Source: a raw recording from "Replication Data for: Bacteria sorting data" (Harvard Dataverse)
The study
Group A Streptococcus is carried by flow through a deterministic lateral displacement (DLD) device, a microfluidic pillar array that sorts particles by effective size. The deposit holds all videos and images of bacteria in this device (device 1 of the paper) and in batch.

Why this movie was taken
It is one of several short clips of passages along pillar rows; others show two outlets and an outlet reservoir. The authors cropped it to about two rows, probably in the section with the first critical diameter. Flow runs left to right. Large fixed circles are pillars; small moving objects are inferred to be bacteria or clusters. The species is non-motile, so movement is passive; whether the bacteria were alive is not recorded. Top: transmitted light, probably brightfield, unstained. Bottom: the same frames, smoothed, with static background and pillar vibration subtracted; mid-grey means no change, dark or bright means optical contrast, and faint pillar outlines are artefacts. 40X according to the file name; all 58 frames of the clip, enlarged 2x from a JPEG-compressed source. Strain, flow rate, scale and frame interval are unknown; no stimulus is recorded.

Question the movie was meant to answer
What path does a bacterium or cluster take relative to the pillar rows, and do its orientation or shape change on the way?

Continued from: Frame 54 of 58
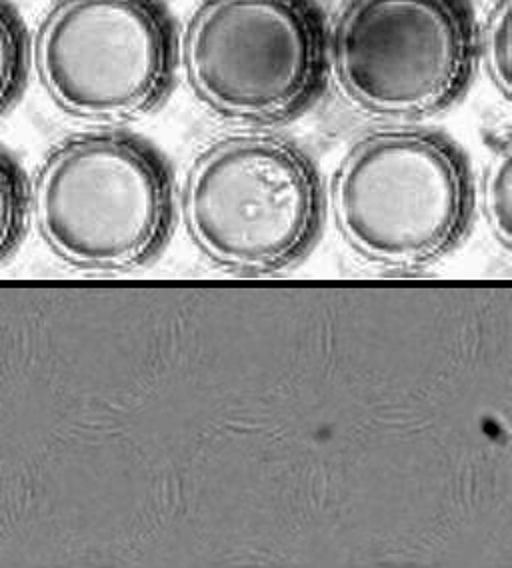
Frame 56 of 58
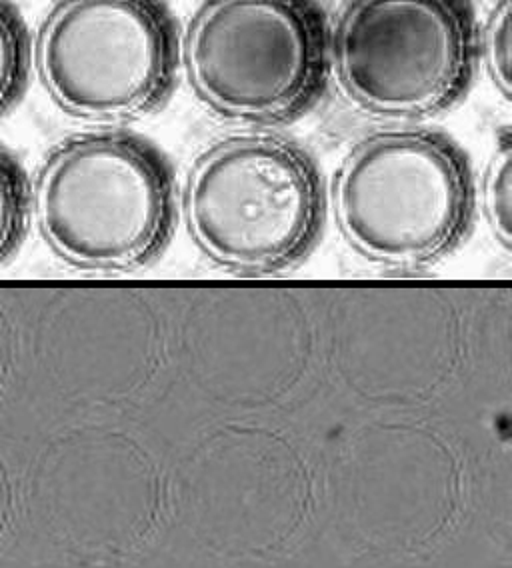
The flow is lifting the chain toward the fourth lower pillar's upstream shoulder and out of view. It still climbs gently, with no sign of being drawn into the opening, so a fourth lane-keeping passage remains very likely, although its crossing of that pillar will not be seen here. Its body continues to look steeper, with the paler lower end still slightly downstream, which fits the in-plane rotation already under way. The edge of view now cuts into the chain, however, so near-upright orientation is only probable, and neither the end of the tumble nor any change in length or pace can be judged.

The fainter unit has stopped sinking in the opening behind the second lower pillar and barely begins to rise, so it too will probably keep its lane. It changes from a compact spot to a short oblique body, downstream end raised. This supports a pair or short chain over a single coccus, and probably reflects rotation or a return toward the focal plane. It now keeps roughly the chain's pace.

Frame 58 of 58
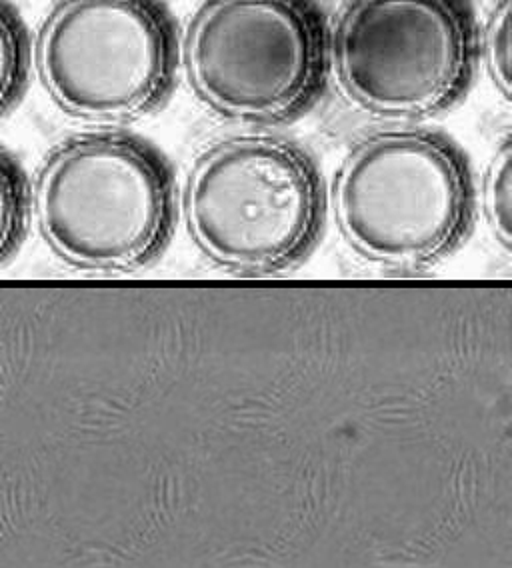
The chain has now left the field at the fourth lower pillar's upstream shoulder, with only a dark remnant at the edge of view. It was not drawn down beside that pillar while visible, but neither its fourth crossing nor the end of its turn was recorded.

The fainter unit has been carried onto the third lower pillar's upstream shoulder, so it too has very likely cleared this opening in its lane. Its steps are small and even and its path almost level, so the narrowing gap has yet to speed it up. Its raised downstream end comes down toward level, consistent with forward rotation by wall shear and stretching flow, but its contrast then fades and its outline becomes irregular, so a shape change cannot be inferred.

Overall, both units stayed in their lane through every passage seen to completion, and the chain completed about one half-turn and began another with no sign of breakage. This is what bumping would look like, but the rows are tilted so slightly that a zigzag could repeat far beyond this view, so the mode is not settled by the path alone.

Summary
Non-motile Group A Streptococcus is carried passively, so fluid speed, wall shear and pillar contact probably set its path and angle. An elongated unit, at most about twice as long as wide and probably a pair or short chain, entered at frame 1 and crossed the lower pillars' crests at about frames 14, 29 and 43. It sped up in each gap and slowed in each opening, then left view by frame 58 before a fourth crossing. It climbed each upstream shoulder and sank only slightly behind each pillar, never dropping between rows. It also rotated forward. Level at the first crest (frame 14), it tipped down (frame 18), swung through upright (frames 21–23), came down to about 20 degrees downstream-high (frames 30–32), paused and tilted back slightly (frame 37), and was nearly level again past the third crest (frame 45). It then tipped down and turned toward upright once more (frames 48–55). A fainter unit, visible from frame 16, kept the same lane past two pillars and reached the third pillar's shoulder at frame 58. Neither unit visibly broke, but individual cells were never resolved.

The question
The movie answers it partly. The path is clear: the chain stays between the two rows, passing close above the lower pillars (frames 14, 28–32 and 43–45), and the fainter unit does likewise. The authors labelled the clip "displaced", and the path fits bumping, but the movie cannot prove it. Wall contact is hidden by the pillar rims, and the rows rise only about one degree; if the flow runs along the field's edge, a zigzag would change rows only once in fifty-odd pillars (a related array tilted 0.83 degrees has a repeat of 60, PMC13118485). Orientation does change: one forward half-turn can be followed frame by frame between frames 10 and 30, and a second begins at frames 48–55. It is uneven, fast after the first pillar and stalled after the second. Shape change is not established, because the short, broad outlines (frames 21–23 and 51) were brief and could be out-of-plane tilt, folding or focus.

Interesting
1. Angle on leaving a pillar may decide the next turn. The chain left the first and third pillars tipped down and then turned toward or through upright; it left the second raised and stayed elongated. After the raised exit it also sank least toward the lower row, and after the third pillar it sank deepest and moved slowest, so angle may influence height above the pillars too, or the reverse. I am moderately unsure, with three passages of one chain. Tracking many chains, alongside rigid rods in the same array, would test it.

2. The chain briefly looked shorter, by roughly a fifth, and broader in two openings (frames 21–23 and 51). It could be tilting out of plane or folding at flexible septal junctions; tilt seems likelier because its length returned. Confidence is low to moderate. Fast imaging at two focal depths with a membrane or wall stain, comparing chain lengths, would separate these.

3. The fainter unit, perhaps a pair or short chain, kept the same lane, generally a little slower at the same places. In DLD the effective size of a non-spherical particle depends on its orientation in the gap, and pneumococci have been sorted by chain length (PMC7770818). Width or changing orientation may therefore matter as well as length, or this unit may simply travel at another depth or be in a long zigzag. Confidence is low. Sorting sonicated single cells, pairs and long chains, with depth measured, would test this.

